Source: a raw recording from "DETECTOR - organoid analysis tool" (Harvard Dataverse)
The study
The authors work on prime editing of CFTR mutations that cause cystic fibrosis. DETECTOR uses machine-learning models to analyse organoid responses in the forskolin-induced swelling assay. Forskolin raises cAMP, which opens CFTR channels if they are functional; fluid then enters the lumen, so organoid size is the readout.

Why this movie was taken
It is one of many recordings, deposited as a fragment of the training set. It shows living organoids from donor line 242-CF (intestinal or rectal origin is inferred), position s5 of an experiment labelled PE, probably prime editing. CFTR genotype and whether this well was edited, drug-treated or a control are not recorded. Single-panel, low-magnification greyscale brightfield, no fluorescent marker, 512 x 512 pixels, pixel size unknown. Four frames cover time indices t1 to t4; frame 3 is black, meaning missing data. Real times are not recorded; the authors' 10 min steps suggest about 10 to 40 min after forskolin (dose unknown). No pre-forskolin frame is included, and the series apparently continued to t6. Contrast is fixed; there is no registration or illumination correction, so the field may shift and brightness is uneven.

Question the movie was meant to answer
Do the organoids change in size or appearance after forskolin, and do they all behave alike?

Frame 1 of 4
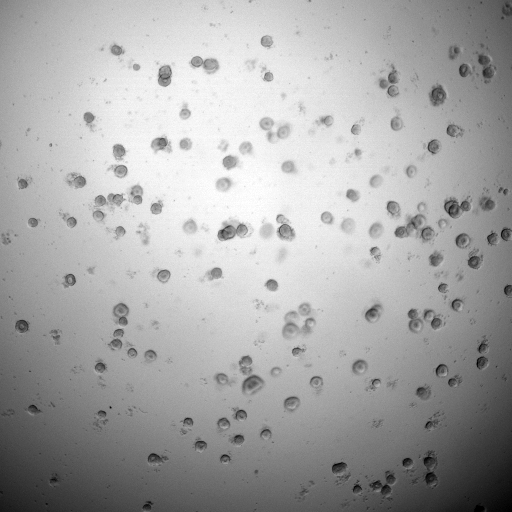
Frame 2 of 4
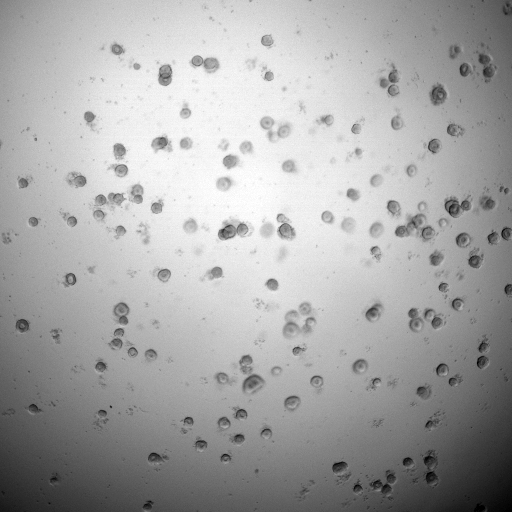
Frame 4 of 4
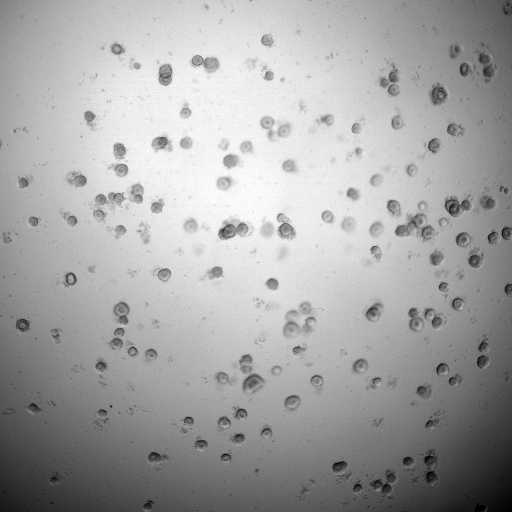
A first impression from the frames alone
Rare, progressive lumen opening in a population that otherwise does not swell. Seen: at least four organoids gain a clearer centre in the same direction over both intervals, while the typical organoid keeps its cross-section within a few percent. Established: organoids with little apical CFTR swell poorly to forskolin. Inference: responders may carry more functional CFTR, for example after rare editing if this well was edited, or may differ in residual activity, maturity or wall stiffness. The drug reaches all organoids through the same bath, so an all-or-few pattern points to differences between organoids. Three of the four are weak changes at this magnification, and the well's treatment is unrecorded.

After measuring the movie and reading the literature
A few patient organoids open; most do not
In one well of gut-type mini-organs from a cystic fibrosis donor, 3 of 113 clearly opened their hollow centre after a drug that activates the affected channel, and in a second well 2 of 124 clearly swelled, while nearly all the rest barely changed; why is unknown, because the wells' treatment is not recorded.

What cannot be tested comes first. No unedited, inhibitor-treated or forskolin-free well of this line is available, and no organoid was sequenced. The cause of what follows is open.

Forskolin raises cAMP, and an intestinal organoid with working CFTR then secretes fluid into its lumen (established). In the main movie I scored 113 objects by the change in centre-minus-wall brightness. Six rose beyond z 3.5 and none fell as far. All four organoids named by the first reader are among the top five, but only three of 113 are robust, with a lumen increase at all nine contour settings: left (z 15.6, lumen 19 to 36 pixels), upper left (11.2) and far left (8.8). The fourth, below-right, is marginal: z 4.8, six of nine settings, and part of its change could be focus. An unnamed one, (463,70), is similar (five of nine).

Some measurements went the other way. Outer growth of the four is 1.07 to 1.29 by contour but 0.96 to 1.12 by edge position, and a simple bright-pixel count rises steadily only in the left organoid. The score correlates weakly with sharpness change (rho 0.26), yet sharpening frame 1 artificially adds at most z 3.8, too little for the three robust cases. The rest show a median outer ratio of 1.00 among 89 measured.

The other movie, s28, repeats the pattern. Two of 124 objects clearly swell, 1.45-fold and 1.31-fold in area, at every setting; one had a lumen at t0 and the other opened one. Two further openers there are weak and one is focus-affected. All four lie near each other (post hoc p 0.001), unlike those in the main movie (p 0.81), so clustering is not claimed.

The frames are single exported planes, so projection or averaging did not produce this; an organoid turning or shifting in depth could explain the weak cases. Missing frames hide the time course.

Rare repair by prime editing would fit: PMC8356249 reports a single swelling organoid in a silent field, repaired by sequence, and never more than four repaired per prime-editing condition. I give genotype differences about 45%. Ordinary differences in residual activity, maturity or lumen state get about 40%; openers in the main movie already had clearer lumens at the first frame, though that is about 10 minutes after forskolin, and uneven swelling without editing is known.

The source paper could not be read. What remains new is only another donor line showing a known kind of rare response, of unknown cause.

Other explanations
1. Non-genetic differences (residual CFTR activity, maturity, existing lumen, wall stiffness): about 40%. For: in the main movie the six z>3.5 objects already had higher lumen contrast at frame 1 (p<0.001), though that frame is about 10 min after forskolin and the score uses the same quantity; heterogeneous single-organoid swelling occurs without editing, partly from small or nonviable structures. Against: in s28 the baseline difference is not significant (p 0.073, 4 openers), and only two organoids grow consistently. Untested.

2. Weak or uneven response in a modulator-treated well: about 8%. Treatment is unrecorded; the median organoid in the main movie does not move, and that of s28 grows 1.5%.

3. Focus or rotation: about 5% for the five robust cases, 30-50% for the weak ones. In s28 (134,318) sharpness rose 1.24x and a lumen increase is found in only 2 of 9 settings; (112,200) in 5 of 9. Artificial sharpening moves the two clear s28 swellers by z 1.2 or less, against 8.6 and 12.7 observed.

4. Noise or selection: under 3% for the robust cases. Positive and negative tails beyond 3.5 are 6 to 0 (main) and 4 to 0 (s28).

5. Uneven forskolin or another local effect: about 4%. Main openers are not clustered (p 0.81) or left-sided (p 0.16). Against this, the four s28 openers are clustered (post hoc p 0.001) and left-sided (p 0.02), but two of those four are weak.

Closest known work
Nearest: PMC8356249 (passages opened). Prime editing of F508del intestinal organoids: forskolin gave swelling in a single transfected organoid, sequencing showed heterozygous repair, prime editing never gave more than four repaired organoids, and unrepaired clones did not respond; a scrambled-guide control is included. Captions of Figs 3B and 4A describe before/60 min images with the repaired organoid arrowed. Same: rare swellers among non-swellers. Differs: treatment and genotype are known there. Left as new here: only another donor line, with small lumen changes of unknown cause.

PMC10937908 (passages opened): individual brightfield organoid segmentation, lumen fraction, and heterogeneous swelling with modulators, no editing.

PMC6685978 (passages opened): edited CF organoids, larger at rest and swelling more; well averages.

PMC13763470 (passages opened): swelling against known wild-type cell fraction in lung organoids; detected from about 10-18%.

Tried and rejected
The first segmentation failed on the main movie (3 objects) and was replaced. A fixed-threshold bright-pixel count did not reproduce steady opening except in the left organoid; contour areas were used instead and then tested over nine settings. (491,238) was rejected (0 of 9); s28 (134,318) was rejected as focus-affected (2 of 9). Uniform focus change, tested by blurring and sharpening frame 1, is rejected for the robust cases only. Radius does not distinguish openers in the main movie (p 0.42); in s28 openers are larger (p 0.03, n=4). Excerpting: frames are single-plane JPEG exports, not projections or averages; missing frames and missing t0 in the main movie cannot create the change, but hide its start, course and endpoint.

